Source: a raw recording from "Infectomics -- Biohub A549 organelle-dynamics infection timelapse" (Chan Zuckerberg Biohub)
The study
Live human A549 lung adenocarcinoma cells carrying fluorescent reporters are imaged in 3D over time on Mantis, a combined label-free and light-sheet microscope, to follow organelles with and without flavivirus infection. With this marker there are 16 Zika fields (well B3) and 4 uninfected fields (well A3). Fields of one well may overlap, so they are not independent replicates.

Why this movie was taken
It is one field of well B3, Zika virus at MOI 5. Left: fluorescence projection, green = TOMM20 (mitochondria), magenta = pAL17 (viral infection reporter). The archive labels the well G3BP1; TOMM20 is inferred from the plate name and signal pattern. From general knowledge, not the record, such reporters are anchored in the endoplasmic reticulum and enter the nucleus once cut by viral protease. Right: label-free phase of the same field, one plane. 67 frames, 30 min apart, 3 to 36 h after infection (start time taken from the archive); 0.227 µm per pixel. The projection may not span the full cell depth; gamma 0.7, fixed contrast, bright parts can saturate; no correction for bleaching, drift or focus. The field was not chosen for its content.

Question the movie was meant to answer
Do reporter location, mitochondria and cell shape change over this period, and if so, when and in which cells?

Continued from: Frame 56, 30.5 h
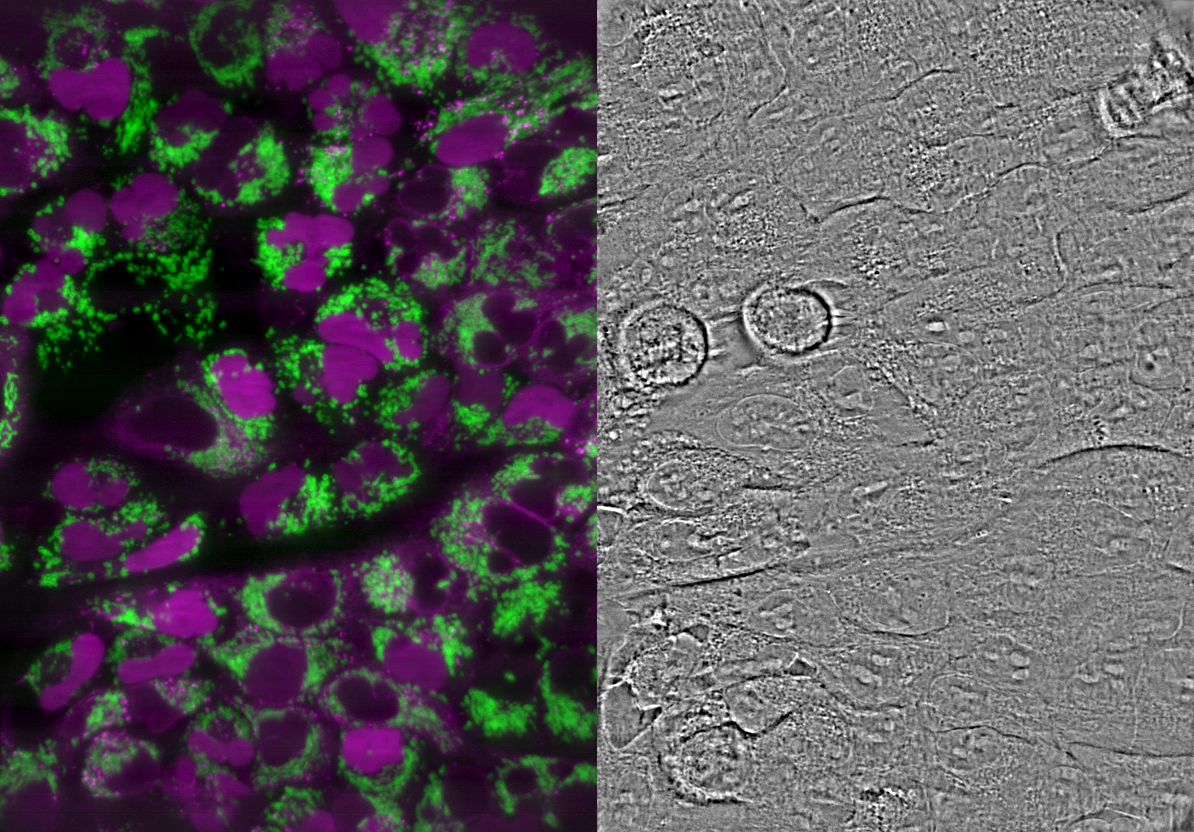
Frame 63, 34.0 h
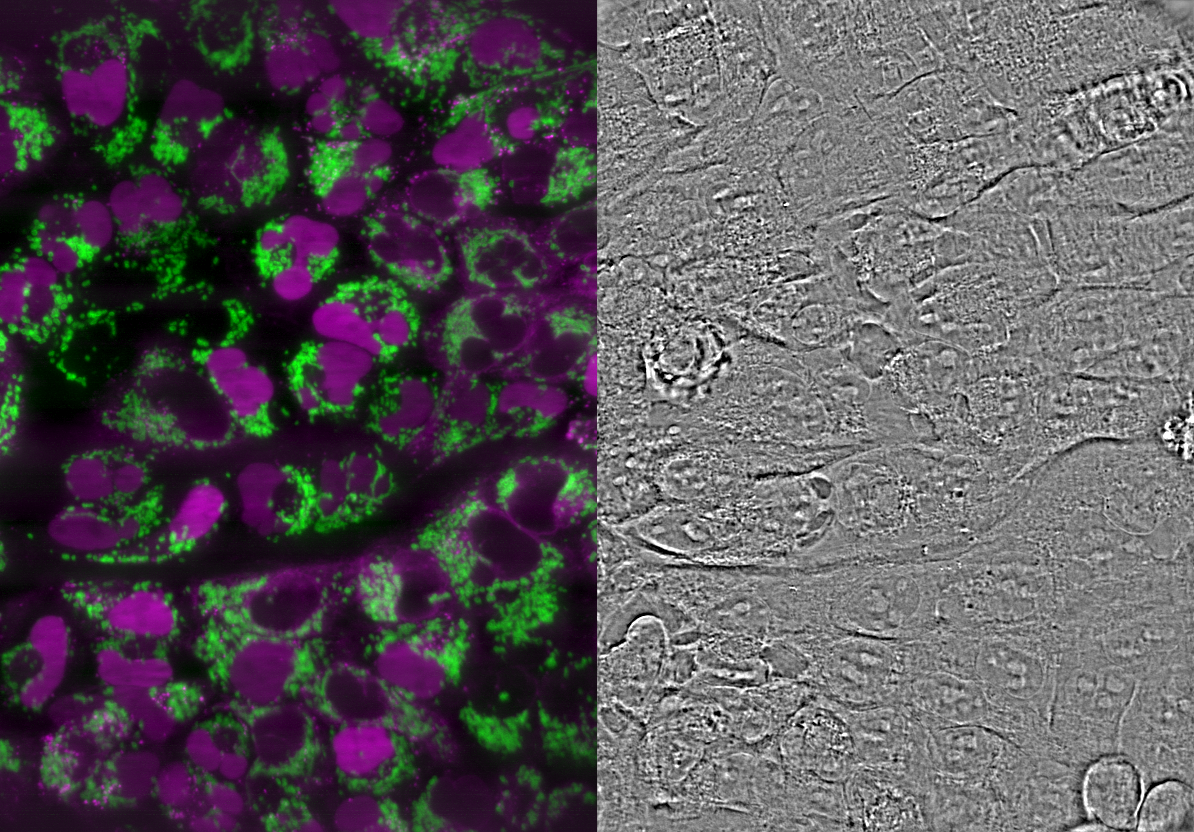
Switched cells now begin to contract. From about 32 to 33 h, the upper-left switched cell, cells of the central cluster and cells in the row above the lower gap sharpen their edges, and smooth spaces open between them by 33.5 h. They keep pAL17 in lobed nuclei, and one central lobe becomes nearly spherical, so envelopes deform without losing reporter. Weakened adhesion or raised cortical tension could do this.

The reporter-poor cell nearer the centre stays spherical to 31.0 h, splits into blebbed lobes at 31.5 h and has flattened by 33.0 h, while TOMM20 clusters form new arcs around small dark areas. That fits slow mitosis; division is likely, but two daughters are not certain. Its left-margin neighbour blebs at 32.5 h, turns angular by 33.0 h, then blebs again by 34.0 h, suggesting late division, failed mitosis or injury.

The rough upper-right cell spreads again from about 33 h, making death less likely; at 34.0 h a compact, round, pAL17-filled nucleus appears within it, so it is probably infected. A lower-right cell rounds by 33.0 h and is a pair at 34.0 h. A blebbed cell at the right margin may be dying, infection state unclear. The end-of-row cell did not round, weakening my premitotic reading: thin mitochondria lie across its nucleus, perhaps in grooves. The punctate cell moves its mitochondria to the opposite side of its nucleus, without clear pAL17 release.

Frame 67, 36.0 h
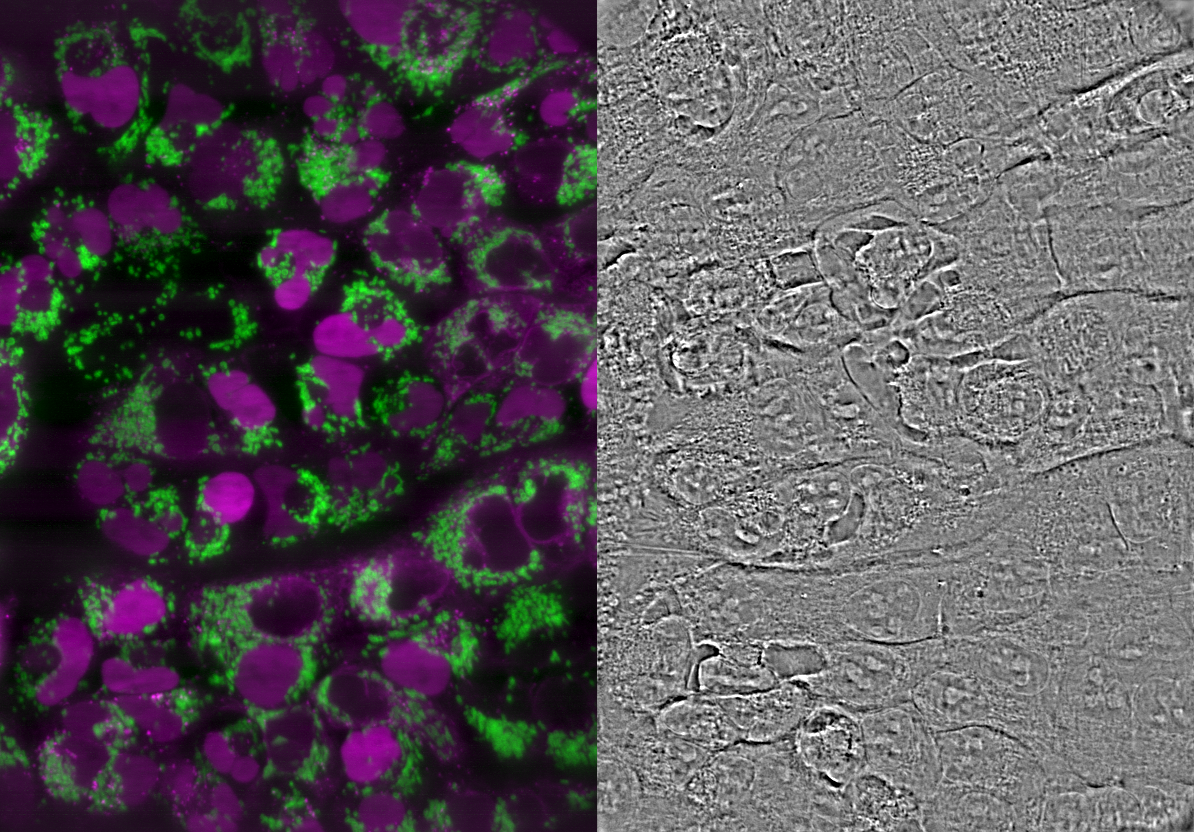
The contraction of switched cells deepens and becomes the clearest shape change so far. In the central cluster with lobed, pAL17-filled nuclei, cells that began to draw in before 34 h retract further by 36.0 h, with sharp edges and wide smooth spaces between them. The switched upper-left cell stays contracted around a nucleus that has been lobed since before it filled. Late infection may be weakening adhesion or raising cortical tension, although crowding or premitotic retraction could contribute.

Above the lower gap, a brightly switched cell retracts its long mitochondrial tail: its nucleus rounds, and by 36.0 h mitochondria ring a TOMM20-poor zone beside it. That fits remodelled ER gathered around a centrosome-Golgi region. The upper-right cell, spread again after hours of rounding, keeps a compact, pAL17-filled nucleus, so a switched cell can survive a long rounding.

The lower-right pair flattens by 34.5 h, so division succeeds; the blebbed reporter-poor cell partly flattens too, weakening a failed-mitosis reading. The rough right-margin cell leaves view, fate unknown. The punctate cell's nucleus stays dark at 36 h. Release thus precedes shape change by many hours, without obvious mitochondrial collapse. In three uninfected fields at the same time, nuclei stay oval and unfilled and the sheet stays closely packed, so the filled, lobed nuclei go with infection.

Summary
A549 cells formed a motile, proliferating sheet that kept dividing while Zika infection probably advanced cell by cell. At 3 h, pAL17 was mainly punctate and cytoplasmic, most nuclei were dark, and TOMM20 marked mostly tubular mitochondria. Mitoses ran from 3.5 h to about 34 h, and migration and respreading nearly closed the gaps. If pAL17 works like similar reporters, viral NS2B-NS3 protease cuts its ER anchor and the freed reporter enters the nucleus (as in PMC9640912). One nucleus filled convincingly between 11.5 and 13 h, two more from about 14.5 h, a central cluster and a cell near the right margin by 19 to 20 h, and more through 27.5 h. Many cells filled without rounding, so mitotic mixing does not explain them. Some nuclei stayed dark to 36 h. Mitochondria packed beside nuclei that were lobed, and by 27.5 to 36 h they looked more punctate in many cells. Switched cells mostly stayed spread until about 32 to 33 h, when several began to contract; by 36 h wide spaces had opened between them.

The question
The movie answers partly. Reporter relocation is clear: nuclei are mostly dark at 3 and 7.5 h, a few are filled at 16 h, and many at 27.5 and 36 h, with onset differing between neighbours. In three uninfected fields, nuclei do not fill over the same hours, so relocation goes with infection. Mitochondria change too, but less specifically. They polarize beside nuclei, which unswitched daughters also do, and they shorten by 36 h, yet uninfected fields shorten by a similar amount, so light exposure, crowding or time in culture could explain most of it. Early rounding was mostly mitosis. Contraction of switched cells starts near 32 to 33 h and is stronger than in most uninfected areas, where the sheet stays closely packed; isolated edges sharpen there too. One infected well and one uninfected well, each with fields that may overlap, cannot settle the cause.

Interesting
1. Switched nuclei become lobed, with mitochondria in the clefts, yet retain pAL17 (27.5 and 36 h); uninfected nuclei stay oval. In another human cell line, Zika virus packs the ER into a compartment beside a bean-shaped nucleus in most cells by 24 h (PMC8699624), so pressure from such a compartment is the likeliest cause. One upper-left nucleus was lobed at 12 h, before it filled, so earlier division faults may add to this. Confidence in the shape difference is high, in the cause moderate. Test: label lamin, viral RNA or NS proteins, and microtubules, then depolymerize microtubules.

2. Cytoplasmic pAL17 puncta fall by about two thirds from 3 to 36 h, but by roughly 30 to 45 percent in uninfected fields too. Bleaching, dilution or aggregate turnover therefore explains part; cleavage draining a reporter pool may explain the rest. Confidence is high for the loss, low for the cause. Test: measure puncta and nuclear signal per cell with a protease inhibitor, an uncleavable reporter and bleaching controls.

3. Neighbours at the same nominal dose differ by many hours, and some divided cells keep dark nuclei. Viral input, innate response, cell-cycle state or reporter level could explain this. Confidence in the variation is high. Test: track lineages with a cell-cycle reporter, then stain for viral RNA and NS3.

